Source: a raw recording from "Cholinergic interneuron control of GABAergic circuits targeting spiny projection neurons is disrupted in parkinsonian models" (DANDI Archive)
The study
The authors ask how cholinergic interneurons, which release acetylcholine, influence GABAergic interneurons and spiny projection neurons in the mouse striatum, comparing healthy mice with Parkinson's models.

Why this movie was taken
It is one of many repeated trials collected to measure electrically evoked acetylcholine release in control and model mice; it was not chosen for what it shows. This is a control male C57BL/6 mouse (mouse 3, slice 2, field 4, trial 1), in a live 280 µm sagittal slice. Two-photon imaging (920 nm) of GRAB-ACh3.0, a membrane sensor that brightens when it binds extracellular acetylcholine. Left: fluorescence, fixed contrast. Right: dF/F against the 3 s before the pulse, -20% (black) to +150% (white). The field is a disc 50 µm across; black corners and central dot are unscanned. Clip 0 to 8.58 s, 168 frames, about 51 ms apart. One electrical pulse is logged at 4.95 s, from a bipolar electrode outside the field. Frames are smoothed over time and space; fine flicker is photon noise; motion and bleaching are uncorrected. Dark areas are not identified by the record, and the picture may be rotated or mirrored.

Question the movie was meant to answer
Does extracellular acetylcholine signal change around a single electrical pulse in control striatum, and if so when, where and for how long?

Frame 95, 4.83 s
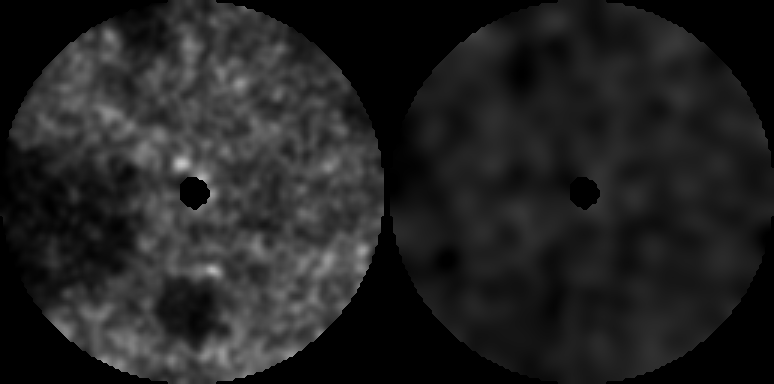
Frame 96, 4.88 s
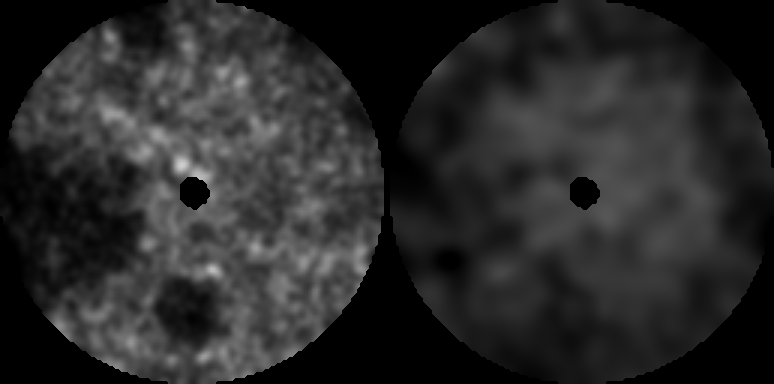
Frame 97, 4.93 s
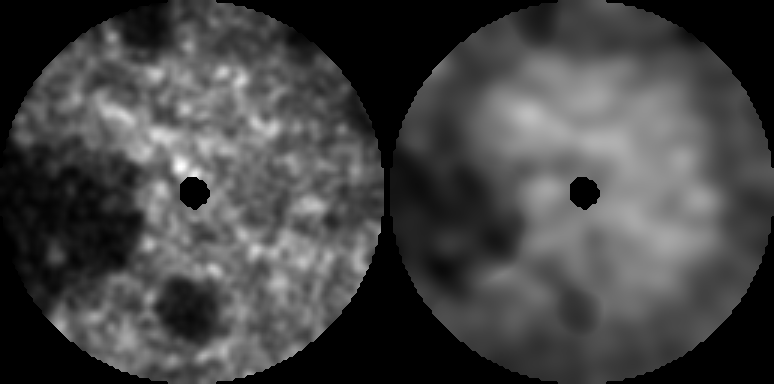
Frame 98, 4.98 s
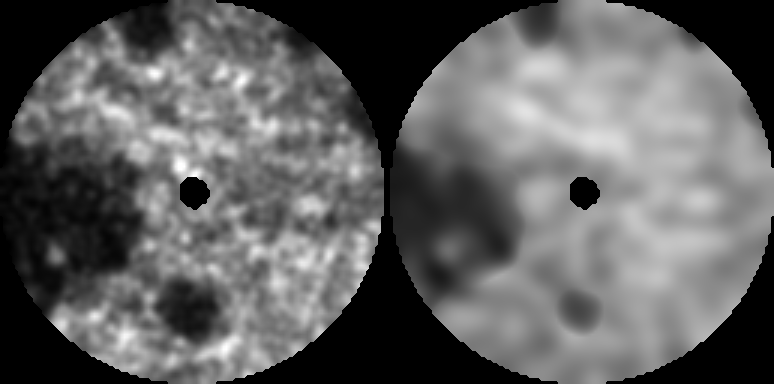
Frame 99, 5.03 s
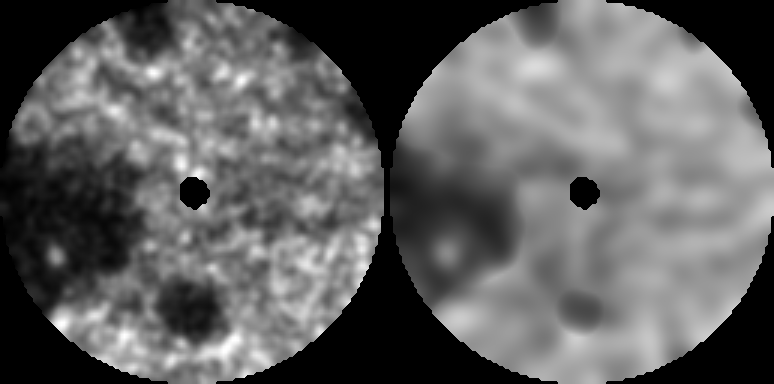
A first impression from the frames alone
The round edge of the first response may act as a sub-frame clock, showing a rise within about 10 ms at the logged pulse time. At 4.88 and 4.93 s the brightened zone ends at an edge that sits at nearly the same radius in both frames, so it is not an expanding front. If each pass runs steadily from rim to centre, which I infer and the record does not state, that radius is reached about 19–20 ms into the pass starting at 4.93 s, or about 4.95 s, which is the logged pulse time. In the close-up the bright-to-dim transition is roughly 5 µm wide even after spatial smoothing. On the same assumption, GRAB-ACh3.0 made much of its rise within about 10 ms. Undoing the quarter-half-quarter temporal smoothing puts the centre near 85–90% in that first pass. So fast a rise suggests that many axons released almost at once at high local concentration, because sensor binding speeds up with acetylcholine concentration. The notes used scan order only to dismiss the gradient, not to time the release.

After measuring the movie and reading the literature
Round response edge is the scan sweeping inward
The bright disc seen at the first response is best explained by the microscope spiralling inward while the tissue brightens everywhere, rather than by acetylcholine spreading from the centre; read as a rough clock it suggests the sensor lit up over roughly 10 to 30 thousandths of a second.

The decisive tests could not be run: the real spiral path, raw pixel times and varied pulse phase are absent, and all six movies log the pulse at the same phase. What follows is therefore an uncalibrated clock.

One electrical pulse brightens the whole 50-µm field, but its first appearance is a disc. In this movie the edge is clear: distance from the scan centre explains 66% of the first-response pattern, against 2% in pre-pulse frames. Its half-level lies near 17-19 µm, a little outside the radius reported. Its presence in two consecutive frames is no evidence against a front, because time smoothing copies one raw pass into both (inference).

The scan-order reading is well supported. Methods state spiral scanning. An inward scan fits best in 6 of 6 movies, decisively in 5, and the disc sits within about 3 µm of the scan centre in those 5, from 4 mice. The sixth is too weak to judge. Timing in one movie cannot separate an inward scan from an outward front; the shared centring does.

The calibration is weaker. The reader took radius as linear in time. Flat noise and pixel count times dwell favour time following area, and linear timing puts onset before the pulse in 4 of 5 usable movies. Yet fit costs are close, one movie switches preference between fits, and the pulse time is rounded. The claimed match of the 15-16 µm edge to 4.95 s is not established.

In this field the climb from 20% to 80% took about 10 ms, but the interval runs to 21 ms and another estimator gives 20 ms. Simulation shows the estimate is biased short for slow rises. Exponential time constants of 5 ms or less fit clearly worse and 15-45 ms fit equally well, though none reaches the noise floor. Four other usable movies favour 15-30 ms or slower. A rise of about 10 ms is plausible here, and not general.

Processing matters. Time smoothing made the pre-pulse glow and repeated edge; the scan made the disc; undoing the smoothing amplifies noise. Differences in amplitude between rings could mimic the shoulder.

Seen: a scan-centred edge and a fast rise. Untested: many axons releasing together at high concentration. Ordinary sensor kinetics explain it equally well.

The source says only that the response rose rapidly. The nearest opened paper, PMC12674127, uses the same sensor and pulse but measures area under the curve. What remains new is a rough within-frame rise estimate. The useful lesson is not to read spatial pattern in a first response frame as biology.

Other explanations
1) Biological front expanding from the field centre (about 2%). For: centre brightens first, and timing alone cannot exclude it in one movie. Against: the disc is within about 3 µm of the scan centre in 5 of 6 movies from 4 mice.
2) Plane front from the electrode side (about 1%). Against: 11-15% of variance explained versus 28-77%.
3) Fixed radial sensitivity or vignetting (about 1%). Against: the change is divided by baseline, and in main the rim equals or exceeds the centre by frame 99.
4) Smoothing alone (about 1%). It explains apparent pre-pulse brightening and the edge repeating in frame 96; time smoothing cannot create a radial edge.
5) Inward scan with linear timing (about 30%, given inward scan). For: close costs. Against: onset before the pulse; a timestamp offset of about 5 ms would rescue it.
6) A rise slower than 10 ms (tau 15-45 ms) with ring-to-ring amplitude differences, in main (about 70%). For: equal or better fit; the shoulder. Against: steep 18-14 µm step.
7) Many axons releasing at once at high concentration: untested; no calibration, axon count or drug trial. Ordinary sensor kinetics are an equal explanation.

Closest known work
Nearest opened: PMC12674127 (Sci Adv, passages). Same: GRAB-ACh3.0, two-photon, single 1-ms 0.3-mA pulse, sample traces at 21.26 fps. Different: quantified by area under the curve, 5.01 fps otherwise, no within-frame timing found.
PMC13320840 (source, passages): same recordings and spiral scan; no within-frame timing found.
PMC8878708 (passages): models striatal acetylcholine as short-lived and local, and says no extensive study of its spatiotemporal profile existed; no such measurement.
PMC10611775 (passages): real travelling ACh3.0 waves in vivo at 20 Hz; differs, because this edge is scan-made.
PMC13449880 (passages): single-pulse ACh3.0 signals in striatal slices; no rise-time passage found.
PMC10272411 (passages): sensor versus patch recording at 10 Hz, with iAChSnFR.
Also opened: PMC11976267 and PMC13174615, without relevant sensor timing in the passages returned.
The ACh3.0 sensor paper (PMC7606762) was not in the collection, so published sensor rise times were not checked.
Left as new: only an uncalibrated within-frame estimate of rise time. Using scan order for timing is established imaging knowledge, though my searches returned no direct example.

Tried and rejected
- Simultaneous and inside-out scan models: decisively worse in 5 of 6 movies, marginally in rec_16207813.
- Off-centre disc and plane front: rejected in 5 of 6; rec_16207813 R2 only 0.05.
- Instant step: simulated step returns 2.4 ms 20-80%; data are slower.
- 20-80% time as a true rise: biased low (true 27.7 ms returns 14.4; 55 ms returns 20; true 13.9 returns 8.6). Main's 10.2 ms may therefore hide a slower rise.
- Isotonic 20-80% in main gave 20.5 ms because the shoulder sits at 0.75-0.83; first crossing gives 10.2 ms. The result depends on method.
- Other movies, first crossing: 15.4 (rec_16208059), 13.1 (16207850, 29 of 150 bootstraps failed) and 11.0 ms (16208088), intervals overlapping main; but their exponential fits worsen below 20-30 ms.
- Joining pass 97 centre to pass 98 rim: near plateau in main and 16208059; poor in 16207794, so not counted as general.
- Best exponential fits stay above baseline noise in main (82 vs 65), so the model is incomplete.
- Undoing the smoothing amplifies noise and is unreliable inside about 5 µm after the first pass.
- Right-panel saturation in 16208059 (19% at frame 98) avoided by measuring the left panel.

